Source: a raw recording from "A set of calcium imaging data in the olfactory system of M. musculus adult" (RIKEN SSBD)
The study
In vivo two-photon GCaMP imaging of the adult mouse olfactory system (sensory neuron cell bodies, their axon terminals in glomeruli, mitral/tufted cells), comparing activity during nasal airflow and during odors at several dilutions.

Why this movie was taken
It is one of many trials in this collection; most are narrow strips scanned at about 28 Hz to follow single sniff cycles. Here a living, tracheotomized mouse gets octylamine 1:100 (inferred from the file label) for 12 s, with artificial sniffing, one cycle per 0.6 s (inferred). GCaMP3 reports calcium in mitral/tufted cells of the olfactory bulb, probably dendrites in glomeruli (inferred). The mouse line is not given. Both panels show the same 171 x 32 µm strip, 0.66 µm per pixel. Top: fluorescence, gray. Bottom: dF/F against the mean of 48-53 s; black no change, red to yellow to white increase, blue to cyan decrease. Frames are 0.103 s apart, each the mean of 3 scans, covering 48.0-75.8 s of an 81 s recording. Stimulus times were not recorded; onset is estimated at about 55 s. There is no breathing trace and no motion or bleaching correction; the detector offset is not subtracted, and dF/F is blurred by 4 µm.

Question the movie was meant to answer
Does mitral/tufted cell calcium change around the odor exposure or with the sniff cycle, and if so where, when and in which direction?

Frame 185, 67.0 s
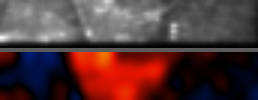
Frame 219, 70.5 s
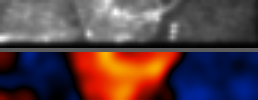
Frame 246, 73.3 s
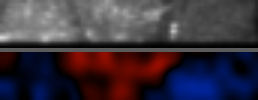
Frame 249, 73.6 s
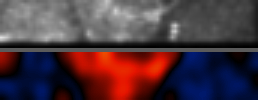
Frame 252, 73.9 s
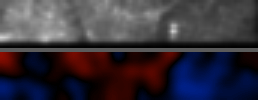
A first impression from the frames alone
Large, slowly decaying calcium response begins near the estimated odor offset. The middle glomerulus answers the estimated onset (55.0-55.3 s) only briefly and falls below baseline by 57.3 s. It then surges from 66.8-67.0 s to about 83% at 68.2 s and takes several seconds to run down, still pulsing with each sniff. Its largest response therefore comes when octylamine is estimated to stop. My summary reports the surge 11.8-12.0 s after the brightest glomerulus's onset in four trials, matching the 12 s exposure. Rebound after inhibition, a sensory-axon off-response, recovery of receptors from a high dose as concentration falls, or a valve or airflow change are all open. A glomerulus that reports odor withdrawal across its whole tuft field would be a notable code.

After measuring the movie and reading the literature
Smell-map unit answers when the odor ends
In one unit of one mouse's olfactory bulb, in four of four trials, the output neurons respond most strongly about 12 seconds after the odor response begins, when a 12-second odor should be ending, and their rhythm with each sniff, already turned upside down during the odor, stays inverted throughout that late response.

What cannot be tested comes first: there is no odor trace, blank switch or second duration, so that the response is to odor withdrawal, and by what mechanism, is inferred. Everything below concerns one glomerulus in four repeats.

Three glomeruli share this strip. The left one answers at odor onset, the right one about two seconds later, and the middle one mainly about 12 s after onset. The reader's observation is right. The middle glomerulus gives a brief +30% response at 55.1-55.3 s, stays close to baseline, then rises at 67.0 s to +86% at 68.3 s, halving by about 71.8 s. Four of four trials show it, at 14-19 times baseline noise. It stops at the gaps, neither neighbour joins in, and the image does not move.

The interval from onset is 11.9-12.0 s in four of four, and the surge follows the 0.6 s variation in odor onset between trials. This excludes a fixed clock time. It does not exclude a fixed delay: onset falls at the same sniff phase each time, so what repeats is a count of 20 sniffs. With a 12 s exposure in the metadata, offset-locking is the natural inference.

Rebound after inhibition is only partly supported. The dip clears baseline range in one of four trials, and for 8 s before the surge calcium is at or above baseline. Pixels that dip most do surge most (r -0.38 to -0.82), but brighter pixels would surge more anyway. An airflow jolt is unlikely: the left glomerulus, with a similar rhythm before odor, shows no surge. A sticky amine falling back into a receptor's effective range is nearly as likely as release from suppression.

The reader missed something more distinctive. Before odor, middle and left glomeruli pulse together with the sniff. At 3.6-4.8 s into the odor the middle one inverts. It is inverted in 40 of 40 later odor windows and 50 of 51 after offset; the left in 1 of those 91, in the same frames, which rules out a timing fault. The inverted region fills the middle glomerulus and ends sharply at the left gap. The right one also responds late in the sniff during odor, so a phase shift is not unique; its persistence through a large late response is. Lingering odor or a lasting circuit change could hold it.

OFF responses of mitral/tufted glomeruli are known (nearest, PMC13066794; PMC3578271), as is inhalation-linked suppression (PMC6597857). I did not find an OFF response carried in an inverted sniff phase, but searches ran out and the likely source paper was unreadable. Varied durations, a blank switch, a concentration trace, dilutions and sensory-axon imaging would decide.

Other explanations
None of these could be tested directly.
1. Concentration passing back through a receptor's effective range (block, saturation or adaptation at high dose, recovery as a sticky amine clears), about 40% as mechanism. For: brief ON going up, surge coming down, decay over seconds; residual odor would explain the lasting phase inversion. Against: ON is in the pre-inversion period, the surge in antiphase, so they are not mirror images; the rise is abrupt at 12 s.
2. Sensory-axon inhibition and off-response as sole cause, about 10%. Input not imaged.
3. Valve click or airflow change, about 5%. Against: the left glomerulus had a similar airflow rhythm before odor (4.7-7.4% against 4.9-5.3%) but no surge; sniff frequency stays near 1/0.6 s (1.65-1.68 Hz). No blank trial.
4. Delayed ON response of fixed 12 s or 20 sniffs, about 8%. Indistinguishable with one duration.
5. Motion, focus, display or crosstalk, under 2%. Shifts negligible, sharp borders, neighbours flat, 4 of 4. Bleed from the left glomerulus would give in-phase, not inverted, modulation.
6. Frame timing fault making the flip: excluded in practice, because the left glomerulus in the same frames is inverted in only 1 of 91 late windows.
7. Averaging or excerpting: frames average 3 scans (0.103 s), giving about 5.8 samples per 0.6 s sniff, enough for the sniff rhythm; faster heartbeat-rate signals could alias but would not reverse one glomerulus alone. The excerpt ends at 75.8 s of 81 s, so full recovery is not seen. The dF/F blur was avoided by measuring the gray panel.

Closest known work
Nearest: PMC13066794 (opened by passages): two-photon imaging of mitral/tufted dendrites in mouse glomeruli; distinct glomeruli respond at odor offset, ON and OFF patterns are anticorrelated, post-odor activity lasts seconds, and release of local inhibition is proposed. Same: glomerulus-level M/T OFF response lasting seconds. Differs: no sniff-phase analysis in the passages read. Left as new: the inverted sniff phase that precedes and outlasts the OFF response, in 1 glomerulus.
PMC3578271 (opened by passages): mouse juxtaglomerular cells; OFF in 3% of responding cells and 2% of responding glomerular regions; varied duration proved offset locking, the test missing here.
PMC4219419 (opened by passages): mitral cells occasionally show off-responses; none in almost 1000 external tufted cell-odor pairs.
PMC6597857 (opened by passages): artificial inhalation; inhalation-linked suppression of M/T calcium, rare, also with clean air. Nearest to the inverted rhythm; passages read describe no phase reversal outlasting odor.
PMC6397952 (opened by passages): M/T cells selective for concentration decrements.
PMC3610170 (opened by passages): apparent offset responses in awake mice from sniff bursts; unlikely under artificial sniffing.
PMC8059884 and PMC7335155, opened by passages: diverse glutamate input dynamics; mixture antagonism in sensory neurons; no matching OFF surge in passages read.

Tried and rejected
- Simple rebound from sustained silence: not supported; calcium at or above baseline for 8 s before the surge in 4 of 4, dip clear of baseline range in 1 of 4.
- Reading the 0.04 s agreement of lags as precise offset timing: withdrawn, because ON occurs at one sniff phase in 4 of 4 and 12 s is 20 cycles.
- Motion, including sniff-locked motion, saturation, repeated frames, edge drift: none large enough.
- First phase analysis used each trial's whole-trace spectral peak (about 1.70 Hz) and gave drifting phases. Redone at 1/0.6 s, phases are flat.
- Against my reading: one post-offset window in FOV1_10 was 114 deg (not counted inverted), windows spanning the surge onset are -101 to -128 deg (distorted by the steep rise), and one left window in FOV1_9 was inverted where its modulation is small.
- Right glomerulus: its phase during odor is itself 100-148 deg late and its pixels are weakly negative in the odor map, so a phase shift is not unique to the middle one; only persistence after offset with strong modulation is.
- Left-glomerulus lag failed in FOV1_6 (r 0.80, implausible); middle ON and right rise used.
- Dip-to-surge link across trials: not interpretable with n = 4; surge and right-glomerulus peak shrink together (ratio 0.57-0.63).
- A planned search on sniff-phase reversal was refused.

